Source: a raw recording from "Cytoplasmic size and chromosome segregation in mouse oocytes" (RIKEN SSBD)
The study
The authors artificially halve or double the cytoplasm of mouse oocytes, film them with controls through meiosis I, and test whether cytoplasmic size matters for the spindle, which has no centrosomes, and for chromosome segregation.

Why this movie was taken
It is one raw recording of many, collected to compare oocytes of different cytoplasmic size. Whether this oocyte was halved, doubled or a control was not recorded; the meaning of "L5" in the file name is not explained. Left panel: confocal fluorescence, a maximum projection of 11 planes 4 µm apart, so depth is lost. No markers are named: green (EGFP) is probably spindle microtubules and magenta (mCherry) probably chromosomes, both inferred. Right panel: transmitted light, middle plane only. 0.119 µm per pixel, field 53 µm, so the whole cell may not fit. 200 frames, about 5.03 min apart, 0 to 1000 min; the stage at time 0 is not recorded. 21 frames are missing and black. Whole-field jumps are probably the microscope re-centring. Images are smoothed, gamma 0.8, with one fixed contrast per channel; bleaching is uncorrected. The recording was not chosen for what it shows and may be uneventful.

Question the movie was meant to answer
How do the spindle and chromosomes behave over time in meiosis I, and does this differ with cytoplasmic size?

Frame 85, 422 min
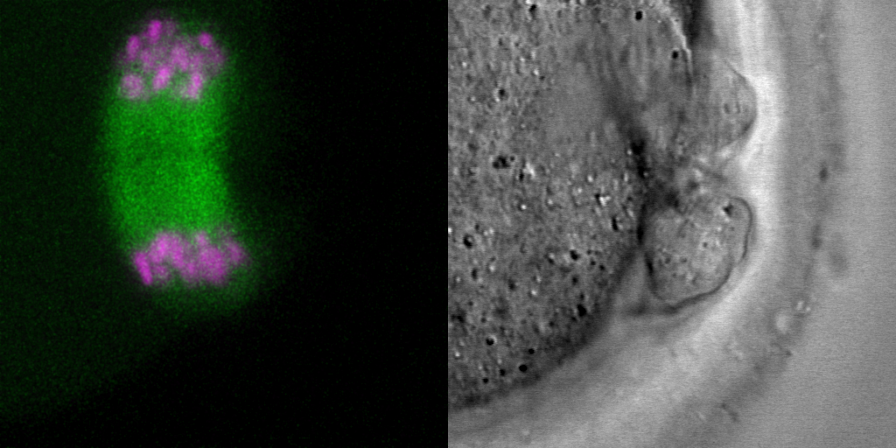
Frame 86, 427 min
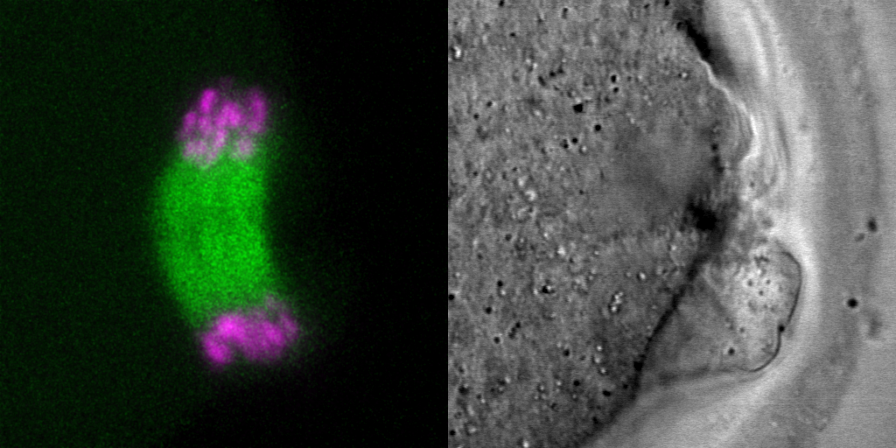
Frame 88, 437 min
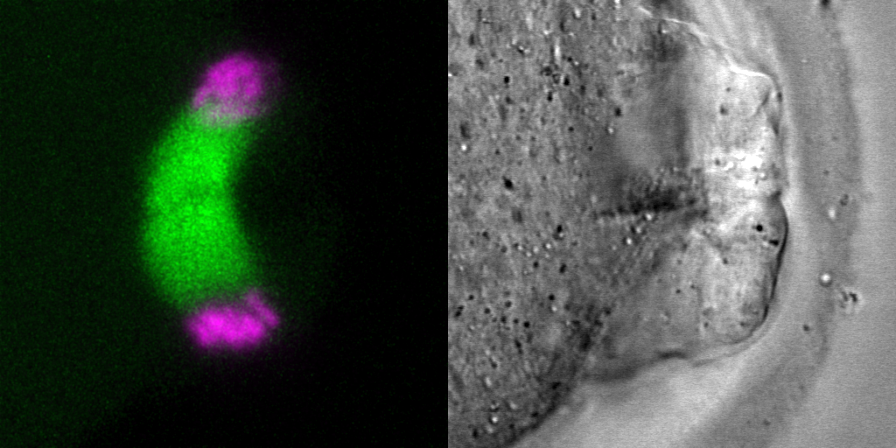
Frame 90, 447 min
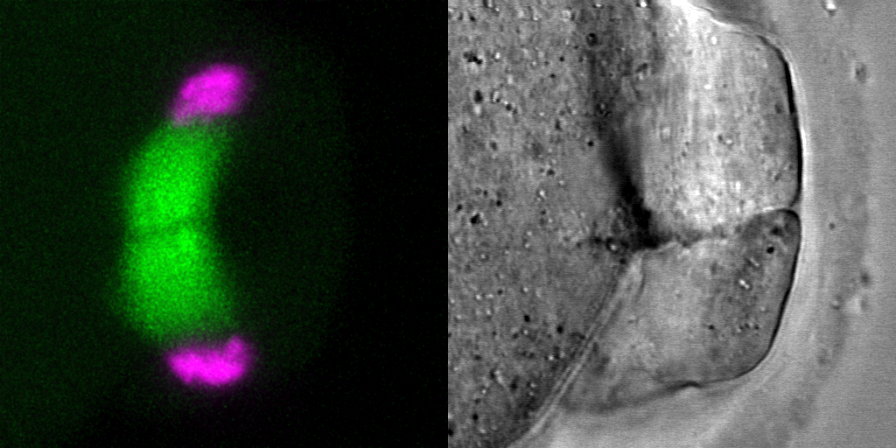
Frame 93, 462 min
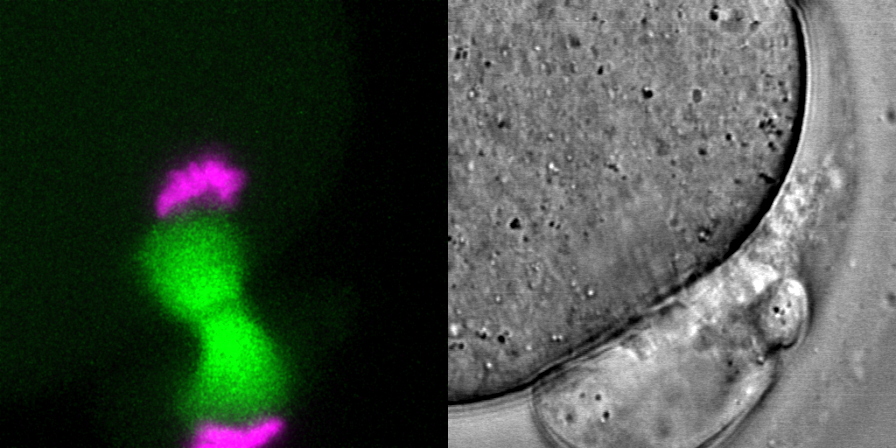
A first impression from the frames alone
The oocyte reverses its choice of polar body before one lobe collapses. Seen: two bulges form (422 min), one shrinks (427), refills (437), becomes the larger lobe (447-452), then is gone by 462 min, and the smaller lobe becomes the polar body. The larger protrusion losing suggests that initial size does not decide the outcome. Established: a similar two-bulge competition is described in activated eggs in meiosis II. Inference: furrow position, membrane closure or tension may decide instead, because the surviving lobe already had the sharper boundary at 447 min.

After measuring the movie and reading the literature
Two egg bulges compete to become polar body
In this mouse egg, and clearly in one of three others opened, the spindle lay along the surface, two bulges formed and only one became the polar body, much as already described in the next division; in the projected images the discarded chromosome set was never the farther one from the cell edge, so a change of choice is not shown.

What cannot be tested comes first: there is no depth, no cortical label and no record of how this oocyte was treated, so neither the cause nor any link to cytoplasmic size is tested.

A mouse oocyte normally discards one homologue set in a single bud. Here the spindle entered anaphase I lying along the surface, and two bulges formed, one beside each set, with a cleft over the midzone by frame 85. Both appear in transmitted light and in the outline of the projected green background, so focus alone did not make them. By frame 93 the upper bulge is gone from the oocyte outline and the lower one is the polar body. That part of the observation is right.

The "reversal" is weaker. Edge heights of both sides fall together to frame 87 and rise together to frame 91. The lower side's lead at 87-89 holds in all six settings; the upper side's lead at 90-92 does not, although by eye it is larger at 90-91. The extruded set lies nearer the cell edge in 8 of 8 frames from 84 to 91. Against this, the gap shrinks from 4.4 to about 1 µm at 88-89, and a projection could hide a flip there. A change of choice is not shown; it is not fully excluded. The late swelling may be cytoplasm returning to a lobe that is rejoining the oocyte, but its brightness did not rise while it swelled and matched the oocyte only at frame 93, so I leave that near even.

Of three other movies, L18 clearly shows two lobes and loss of one, with the extruded set nearer the edge after an initial tie, though its lobe lead alternates. L16 is ambiguous and L20 left the field. Two oocytes agreeing on distance is weak evidence.

The behaviour is well described in meiosis II: two protrusions, an ingressing furrow, rotation, and late collapse over the internalised set, with the extruded set nearer the cortex early in 76.4% (PMC8448345). In meiosis I, non-perpendicular spindles with early furrowing are published (PMC6168559), and rotation of parallel spindles is cited there as contested. I found no description of two lobes resolving in meiosis I, but only open papers were searched and the source paper could not be read.

This is a clear meiosis I example of a known kind of symmetry breaking. Full 3D stacks with labelled myosin II would show whether distance or bulge volume predicts the loser.

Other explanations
1. True reversal of choice, then loss of the leading lobe. For: B leads in height at f87-89, A appears larger at f90-91, and set A comes within about 1 µm of parity at f88-89. Against: both lobes change together, A's lead is threshold-dependent, and the distance order does not flip in 8 of 8 frames. About 12%; 3D could revive it.

2. Lobes rolling through the focal plane. For: transmitted light is one plane and the field is re-centred. Against: the projection shows the same outlines. As the whole explanation about 5%; as a contributor to apparent size, likely, because bulging toward or away from the viewer is invisible in a projection.

3. Blebbing or damage unrelated to symmetry breaking. For: granular material and a small bleb at f93-96. Against: bulges match the two chromosome sets, and a metaphase II spindle forms afterwards. About 5%.

4. Boundary sharpness or membrane closure decides, as the first reader suggested. At f90-91 B has a sharp outline, but sharpness in one plane depends on focus. Cannot tell.

5. A's lobe deflated instead of merging. For: brightness did not rise as it swelled, and granular remains lie where it was. Against: at f92 its outline runs into the oocyte. Cannot tell.

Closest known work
Nearest: PMC8448345 (passages read). Same = two protrusions over the two DNA clusters, furrow between them, rotation, late collapse of the protrusion over the internalised cluster, and extruded cluster usually nearer the cortex. It links the late collapse to myosin II recruitment as the cluster moves inward. Differs = parthenogenetically activated meiosis II; no statement found in the passages read that relative bulge size swaps. What is left as new: two lobes resolving to one in meiosis I, in 2 of 4 movies, and a possible swap of size lead in one, which is threshold-dependent.

PMC6168559 (passages read): meiosis I; non-perpendicular spindles at anaphase onset were common (midzone distance n=14 against 16 perpendicular) and furrowed about 10 min earlier. It cites a disputed earlier report of parallel meiosis I spindles rotating through 90 degrees. Differs = says it is unknown whether protrusion comes first in meiosis I; no two-lobe regression in the passages read.

PMC3179692 (passages read): same = one-sided furrow by the midzone plus cap protrusion rotates the spindle. Differs = meiosis II.

PMC3690527 (passages read): same = two Cdc42-GTP protrusions resolve to one in meiosis II. Differs = its meiosis I example describes one cap.

PMC7341875 (passages read): meiosis I; single-protrusion pathway in over 90% of controls, and a one-sided furrow with wide bulges after Nampt loss. Differs = no lobe competition in the passages read.

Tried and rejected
A's later lead in edge height did not survive changes of threshold and smoothing. Lobe brightness as a thickness proxy went against gradual refilling in this movie; in L18 it was unusable because the reference region left the cell. Circle fits to the cortex for a spindle rotation angle were unstable after division, radius 28 to 39 µm, so no angle is claimed. Whole lobe volume cannot be obtained: the lobe leaves the field and depth is projected away. 3D distances, myosin II, RhoA and a size-treatment comparison cannot be tested with these files.

